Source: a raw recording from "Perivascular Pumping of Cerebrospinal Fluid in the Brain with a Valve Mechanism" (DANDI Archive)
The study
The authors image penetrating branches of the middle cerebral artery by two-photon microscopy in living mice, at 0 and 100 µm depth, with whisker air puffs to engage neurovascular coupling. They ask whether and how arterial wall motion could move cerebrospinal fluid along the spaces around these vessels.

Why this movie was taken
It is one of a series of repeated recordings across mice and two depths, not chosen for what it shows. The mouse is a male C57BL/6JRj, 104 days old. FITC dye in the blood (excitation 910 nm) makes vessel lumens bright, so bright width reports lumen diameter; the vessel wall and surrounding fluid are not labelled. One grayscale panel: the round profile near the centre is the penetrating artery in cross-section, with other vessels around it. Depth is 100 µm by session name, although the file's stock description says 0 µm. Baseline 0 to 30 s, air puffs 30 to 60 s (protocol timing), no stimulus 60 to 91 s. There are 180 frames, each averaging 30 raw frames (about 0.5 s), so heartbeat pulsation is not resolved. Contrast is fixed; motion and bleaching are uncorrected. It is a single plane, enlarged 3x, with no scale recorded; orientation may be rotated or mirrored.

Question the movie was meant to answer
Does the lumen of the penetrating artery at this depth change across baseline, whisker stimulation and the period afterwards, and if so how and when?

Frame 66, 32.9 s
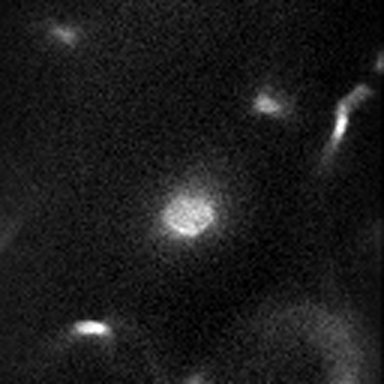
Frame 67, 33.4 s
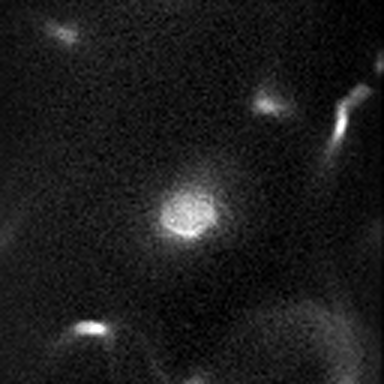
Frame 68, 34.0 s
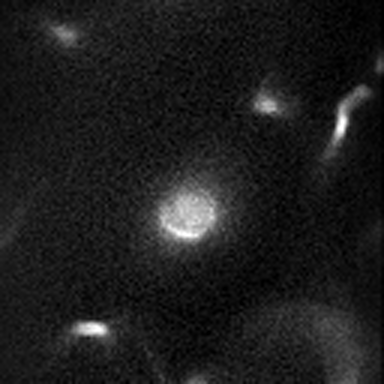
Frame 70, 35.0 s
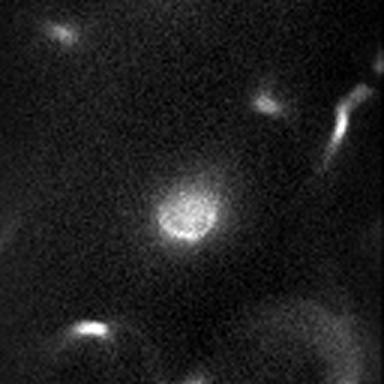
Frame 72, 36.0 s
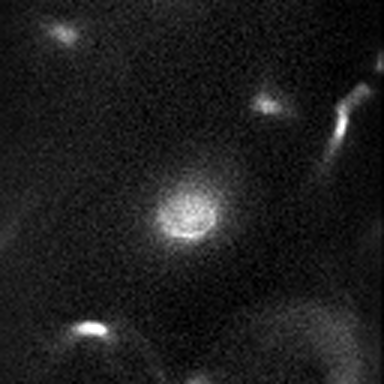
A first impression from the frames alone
The dilation fades fully while the whisker puffs should still be running, with no second phase. Seen: the FITC lumen widens by a little over a fifth between 32.9 and 35.0 s. It falls to about 10% above baseline by 39.5 s and is at baseline by about 52 s, with no later rise up to 60 s. Known: in awake mice an arteriole peaked within 5 s of a 30 s whisker stimulus and then kept dilating, in a late phase that depends on astrocyte calcium (PMC9780254). Inference: the late component may be absent or suppressed here. The animal may have responded to the surprise of puff onset (arousal or startle), or neural drive may have adapted. The notes say another 100 µm recording of this artery fades in the same way, which makes a one-off less likely.

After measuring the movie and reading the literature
Artery dilates briefly at puff onset, then recovers
In this recording a brain artery widens by about a quarter a few seconds after whisker air puffs should begin and is back to its resting size some 15 to 20 seconds later, before the puffs should stop; the same early bump is in all six recordings examined, but only two of the six show no further widening.

First, what could not be tested: actual puff times, wakefulness, movement, pupil, and neuronal or astrocyte activity. The cause of the fade is therefore unknown.

What is seen is clear. The penetrating artery of mouse 310 is stable for 30 s, begins to widen near 32.9 s, peaks at about +27%, halves by 38.5 s and is near baseline by 50-55 s, while puffs should run to 60 s. No second rise exceeds the movie's own baseline fluctuations by any of three edge measures. Simulated late plateaus of 3% or more would have been detected; smaller ones might not.

The early transient is in 6 of 6 movies from 3 mice. Full return without later dilation is in only 2 of 6, both the same artery at 100 µm. Three of 6 rise again before 60 s: mouse 309 by 23%, mouse 310 at 0 µm by 7.8%, and mouse 311 by 3.5% close to 60 s. Mouse 309 at 0 µm holds about 3%. These speak against a general loss of later dilation. The same mouse shows it once and lacks it twice, with trial and depth confounded. What none of the six shows is dilation growing past the early peak.

Could processing have produced this? Averaging 30 raw frames hides heartbeat and blurs onset by half a second, but cannot remove a dilation lasting many seconds; doubling the bin leaves the peak at +26.8%. A single plane could hide or mimic change if focus moved, but other vessels keep their sharpness without a step. The clip is the full 5,400-frame recording. Averaging across trials matters for comparison: the six-movie mean peaks at 13.5% at 35-40 s, with 4.9% at 50-55 s, so it is not a growing late phase either. Contrast scaling is fixed within the movie.

I favour ordinary onset-weighted functional dilation, from sensory adaptation, arousal, or both (about 55%; inference). Short, missed or mistimed puffs are the main rival (about 25%), since onset comes 2.4-3.4 s after nominal start in every movie and the record has no puff log. Missing astrocyte amplification remains possible (about 10%).

The nearest paper opened, PMC9780254, reports an early peak then increasing dilation, averaged over 28 trials in awake trained mice. The six trials here differ, but brain state and training may differ too. The source paper, PMC10509587, could not be opened and may plot these traces.

Verdict: observation confirmed and narrow; mechanism cannot be told. Check the puff timing first.

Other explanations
(1) Puffs brief, mis-aimed, intermittent or stopped early (about 25%). For: a 5-7 s wide response suits a short stimulus (inference); onset is 2.4-3.4 s after nominal 30 s in 6 of 6, so true delivery time is uncertain. Against: second rises in 3 of 6 during nominal puffs, though 309 rec 8 also rises 5.5% after 65 s with no stimulus, so these could be spontaneous. Not testable without logs.

(2) Astrocyte-dependent late phase absent or suppressed (about 10%). For: none above 2-3% in 2 of 2 movies of 310 at 100 µm; 0 of 6 show growth beyond the early peak. Against: no calcium data; 3 of 6 do rise again; single trials against a published average; brain state and training unknown.

(3) Startle or movement only (about 8%). For: phasic shape; in 309 rec 8 motion outliers at 47.6-48.7 s precede its second dilation. Against: no motion outliers near onset in the main movie. Motion was a crude 0.5-s image proxy, so small or fast movement is not excluded.

(4) Optical or processing artefact (about 2%). Against: three edge methods agree; other vessels stay in focus; see averaging note in the report.

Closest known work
Nearest opened: PMC9780254 (passages). Same: 30 s whisker air puff, penetrating arterioles, two-photon, early peak within 5 s. Differs: average of 28 trials, 12 arterioles, 9 awake trained mice keeps dilating through the puff; blocking astrocyte calcium reduces only the late part. It also reports rise-then-plateau under anaesthesia, and bimodal pial dilation without late amplification. What is left as new: only that 2 of 2 single trials of one artery at 100 µm return to baseline during nominal puffs, and that none of 6 trials grows past the early peak.

PMC9010417 (passages): amount of locomotion slows return to baseline of whisker-evoked blood signals; 2 s stimulus, not arteriole diameter.

PMC12886521 (passages): awake penetrating arterioles dilate only when puffs hit the whiskers, not when mis-aimed or with spontaneous whisking; 5 s puffs.

PMC12567072 (passages): valve modelling, gives the source reference.

PMC10849963 (passages): one-minute whisker brushing under anaesthesia, speckle blood flow; no comparable arteriole trace read.

PMC7441569 and PMC7758506: queried words not matched, nothing claimed.

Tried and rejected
- Late undershoot in the fixed-threshold trace (-3.3% at 55-60 s): not accepted, because the lumen dims and the half-maximum trace is at +0.1%; the gradient trace is at -2.0%, within its 3.0% frame SD.
- First window failed on the large artery of 311; redone.
- All-or-none second events and smearing by averaging: tested and dropped. Peak-aligned shapes are alike for the main event and the 309 second event (r 0.98) and 310 second event (0.91), but an unstimulated 309 event at 71 s is less alike (0.74). With one peak in each window high correlations are expected, so this is weak.
- Common decay tau: dropped. It is 4.8-5.5 s in 310 rec 8, 310 rec 1 and 309 rec 3, but 309 rec 8 needs a -8% plateau, 310 rec 2 gives 7.9±1.7 s and 311 rec 8 gives 2.9±0.8 s with a +4.7% plateau.
- Motion as general trigger: no z>5 outlier in the main movie, 310 rec 2 or 310 rec 1; in 309 rec 8 outliers precede the second dilation; in 311 and 309 rec 3 outliers do not precede a clear dilation.
- "Late phase absent in this mouse": rejected, since 310 rec 1 rises 7.8% at 55 s.

